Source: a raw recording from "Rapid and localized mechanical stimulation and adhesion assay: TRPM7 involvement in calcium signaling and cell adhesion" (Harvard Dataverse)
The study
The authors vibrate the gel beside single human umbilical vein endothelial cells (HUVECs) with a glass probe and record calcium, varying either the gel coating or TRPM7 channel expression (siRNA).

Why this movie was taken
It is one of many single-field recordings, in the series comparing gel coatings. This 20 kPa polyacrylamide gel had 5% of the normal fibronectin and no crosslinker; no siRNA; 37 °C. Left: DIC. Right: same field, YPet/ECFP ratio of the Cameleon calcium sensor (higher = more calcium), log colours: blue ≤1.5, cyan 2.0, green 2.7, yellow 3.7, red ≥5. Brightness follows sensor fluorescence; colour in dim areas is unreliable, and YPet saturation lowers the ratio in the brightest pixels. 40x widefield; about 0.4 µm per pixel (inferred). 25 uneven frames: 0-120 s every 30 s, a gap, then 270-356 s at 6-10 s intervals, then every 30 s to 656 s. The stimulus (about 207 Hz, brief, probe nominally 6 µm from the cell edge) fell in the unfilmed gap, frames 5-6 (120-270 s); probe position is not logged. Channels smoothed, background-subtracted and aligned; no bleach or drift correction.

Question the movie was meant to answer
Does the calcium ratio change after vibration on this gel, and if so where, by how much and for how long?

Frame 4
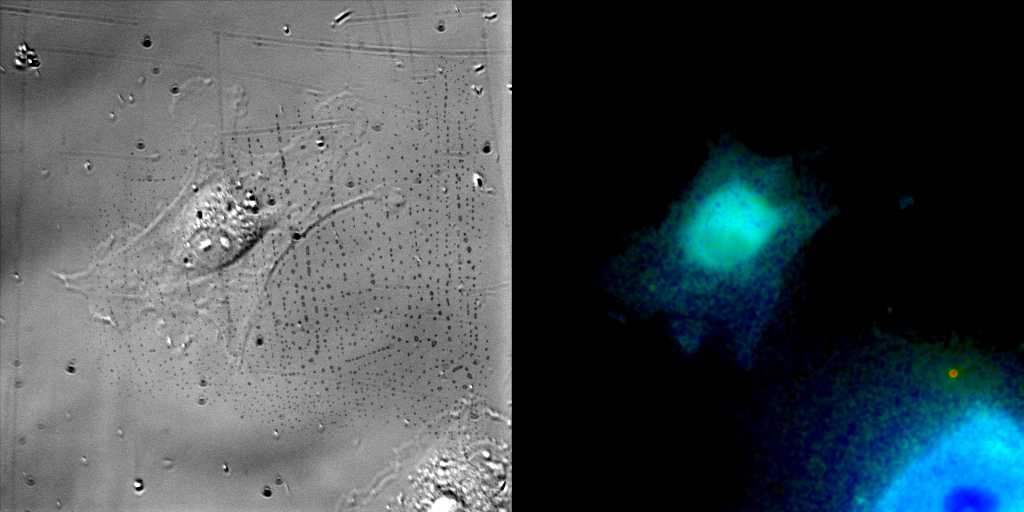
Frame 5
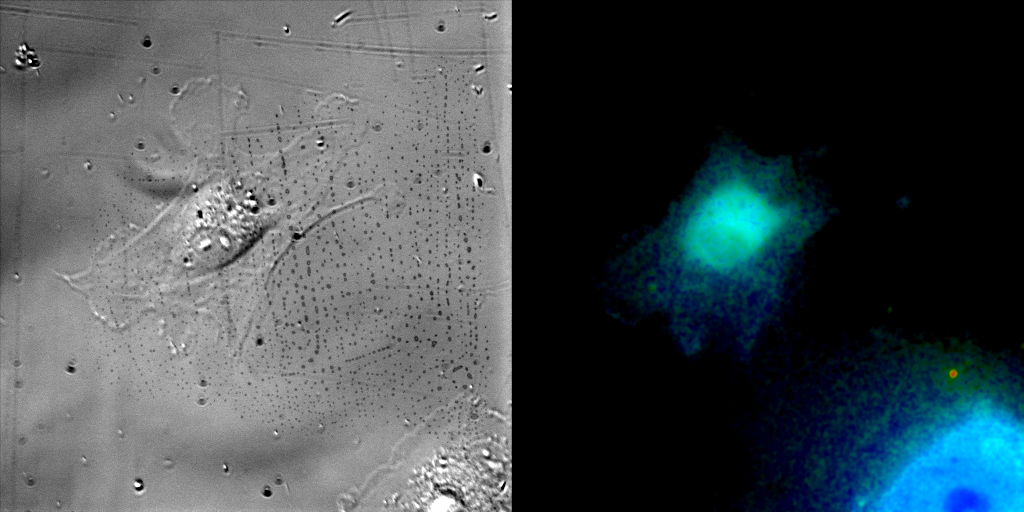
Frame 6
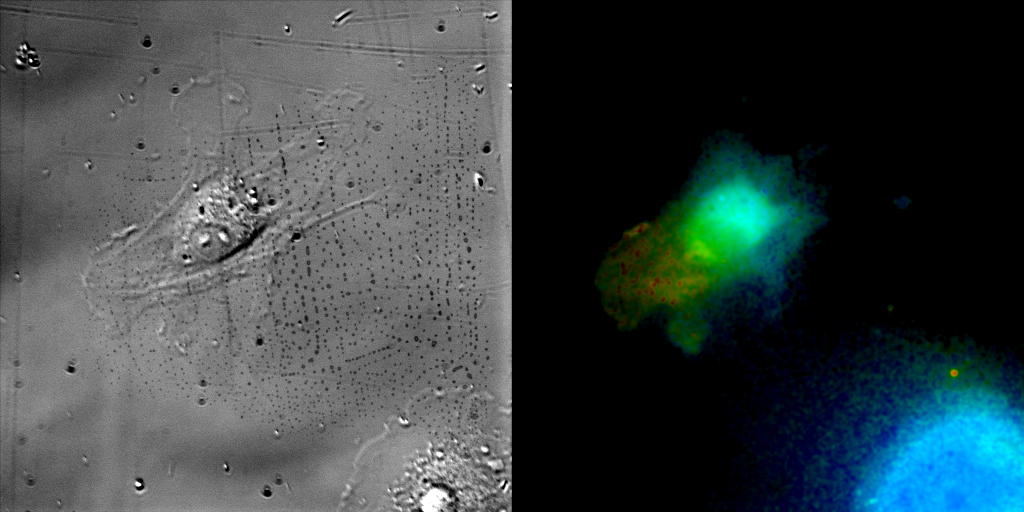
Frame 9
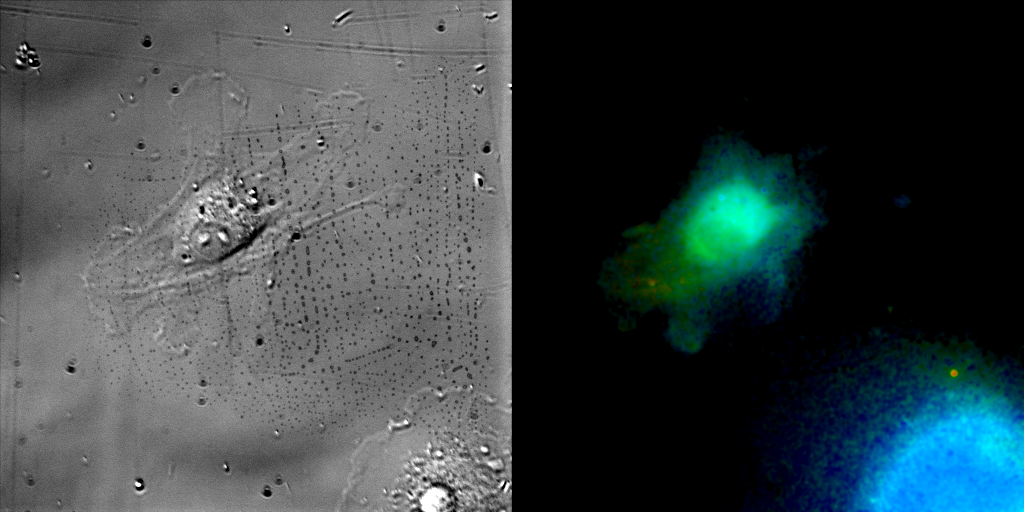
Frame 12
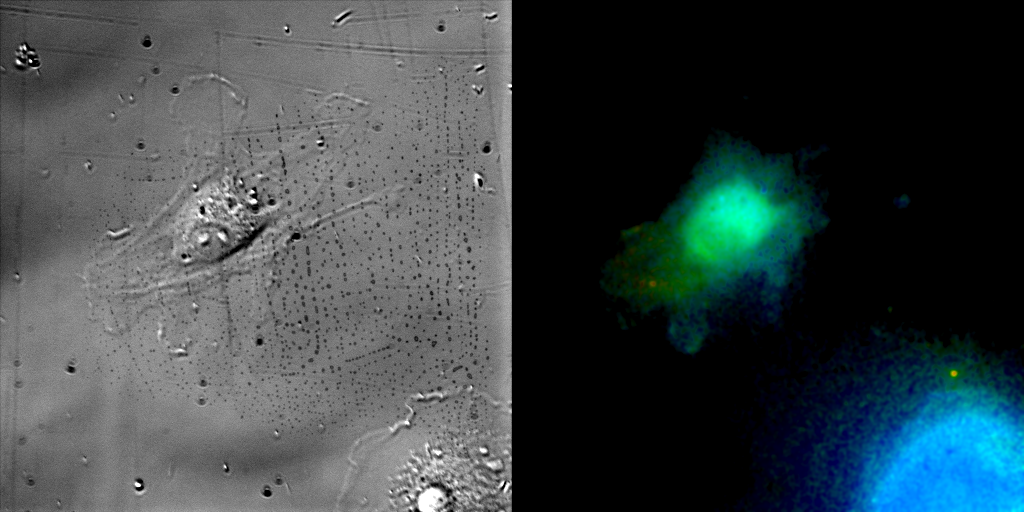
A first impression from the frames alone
Two protrusions are withdrawn, but only one side carries the calcium rise. Seen: after the gap both the pointed left tip and the lower tail are gone. The left lamella averages about 3.4, while the thin lamella that carried the lower tail stays near 2. This acts as an internal comparison: withdrawal of an edge does not by itself leave a high ratio. Inference: the left side may have felt more force, torn more membrane, or held more channels. The tail was already shortening before the gap, so the two withdrawals may differ in timing and cause, and a calcium rise in the tail could have ended before filming resumed.

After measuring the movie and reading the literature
Calcium rise one-sided; both tips already retracting beforehand
After a glass probe shook the gel, calcium rose mainly at the left edge of this one blood-vessel cell, as expected if the probe was on that side, and the two tips that had vanished were both already pulling in before the shaking.

The tests that would settle cause, filming through the vibration, logging the probe and a dye for membrane tears, cannot be run on these files. What follows is one cell with a 150 s blind gap.

The cell had a pointed left tip and a lower tail. After the gap both were gone and the calcium ratio was high only toward the left. This is real: the left lamella went from 1.76 to 3.43, the tail base from 1.74 to 1.80 and the thin lamella beside it from 1.65 to 1.88. Pixels of equal brightness keep the contrast, 3.23 against 1.74, and the field did not drift. Smoothing, colour coding and dim pixels therefore do not explain it, but the missing 150 s could hide an earlier tail rise, and the lost tail cannot be read.

The pattern is a gradient from the left edge, about 1.9-fold nearby and almost nothing beyond 200 px, with the lobe between the sites intermediate. That is what a local stimulus on the left would give. The probe itself is inferred: a shadow in the last frame before the gap is upper-left, but about 100 px from the calcium centre. One-sided rises occurred in 4 of 5 other cells, on low-fibronectin, full-fibronectin and uncoated gels, without comparable edge loss in any of the 5. So in these cells a local rise does not need a lost edge.

The withdrawals are not a clean internal comparison. Both tips were retracting before the stimulus, the left from 47 to 63 px and the tail from 113 to 92 px along its axis. At 270 s both lie within straight-line 95% intervals (left 80 +/-19, seen 81; tail 66 +/-13, seen 57). These are wide. Against simple continuation, the tail was 9-19 px beyond its fitted lines by 276 s, the left tip was 11 px short of its frames 3-5 line, and both edges then nearly stopped. A stimulus contribution is open.

An early, cleared tail rise is less likely because imaging reportedly resumed at once and calcium still spread in frame 7, but the small tail-side rise decayed quickly, so I keep it at about 10%. A tear at the left is untested; the lamella kept its sensor and recovered.

The source paper already says calcium rises mostly near the probe and weakens with distance, and the group's 2011 paper compared near and far regions. What is left is a single-cell coincidence: two retracting tips, one in high calcium. It is ordinary, and weak evidence that withdrawal does not need local calcium.

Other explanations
(1) Tail region rose more and cleared before filming resumed. The deciding test, filming through the vibration, cannot be run, and the stimulus time within 150 s is not logged. For: the tail base falls from 1.05x to 0.99x in 20 s, and the lower lobe halves by 306 s, faster than the left (356 s). Against: the paper says imaging resumes at once; lower lobe and upper area peak in frame 7, so calcium was still spreading. About 10%.
(2) Left edge torn or forcibly detached. No dye test. Against: left tip lies within its earlier trend, lamella keeps sensor and ratio recovers. About 5%.
(3) More channels or adhesion on the left: untestable here, unnecessary given the gradient. About 3%.
(4) Artefact of dim pixels, saturation or drift: brightness-matched pixels and registration speak against it. About 2%.

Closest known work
PMC4422584 (source; passages opened) is the nearest: same cells and stimulus, calcium highest near the probe; I found no edge tracking. Left as new: only that two already retracting protrusions in one cell lay in high and near-basal calcium. PMC3203865 (passages opened): the group's earlier device, near-versus-far ratio comparison, mostly global responses, mainly local when ER calcium pumping or PLC is blocked; no paired protrusions seen. PMC4421034 (review, passages opened): calcium influx at the back of migrating cells promotes retraction and detachment; here a tail is lost beside a near-basal ratio, but in one cell, coarsely sampled. PMC4168753 (abstract only): deformation versus micro-injury in osteoblasts.

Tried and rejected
My first report said the left tip's end matched its trend and quoted different fit windows for the two tips; frames 3-5 give the left tip a miss of 11 px, now stated. It also said the tail base shows no falling residue; it does, slightly. Edge change against calcium by sector gave no consistent relation (rho 0.66, -0.41, 0.31, 0.43, -0.23, -0.14), and those masks were cropped at or near the calcium site in three cells; a check repeats the edge count uncropped. Sensor brightening inflates threshold masks, so a check could hide small losses at hot edges, and thin DIC tips can fall below threshold. In the main cell the masked left edge even moves out by 12-20 px for this reason, while DIC shows the tip lost. Tail mask in a check merged with the neighbour's glow and was discarded; checks failed.

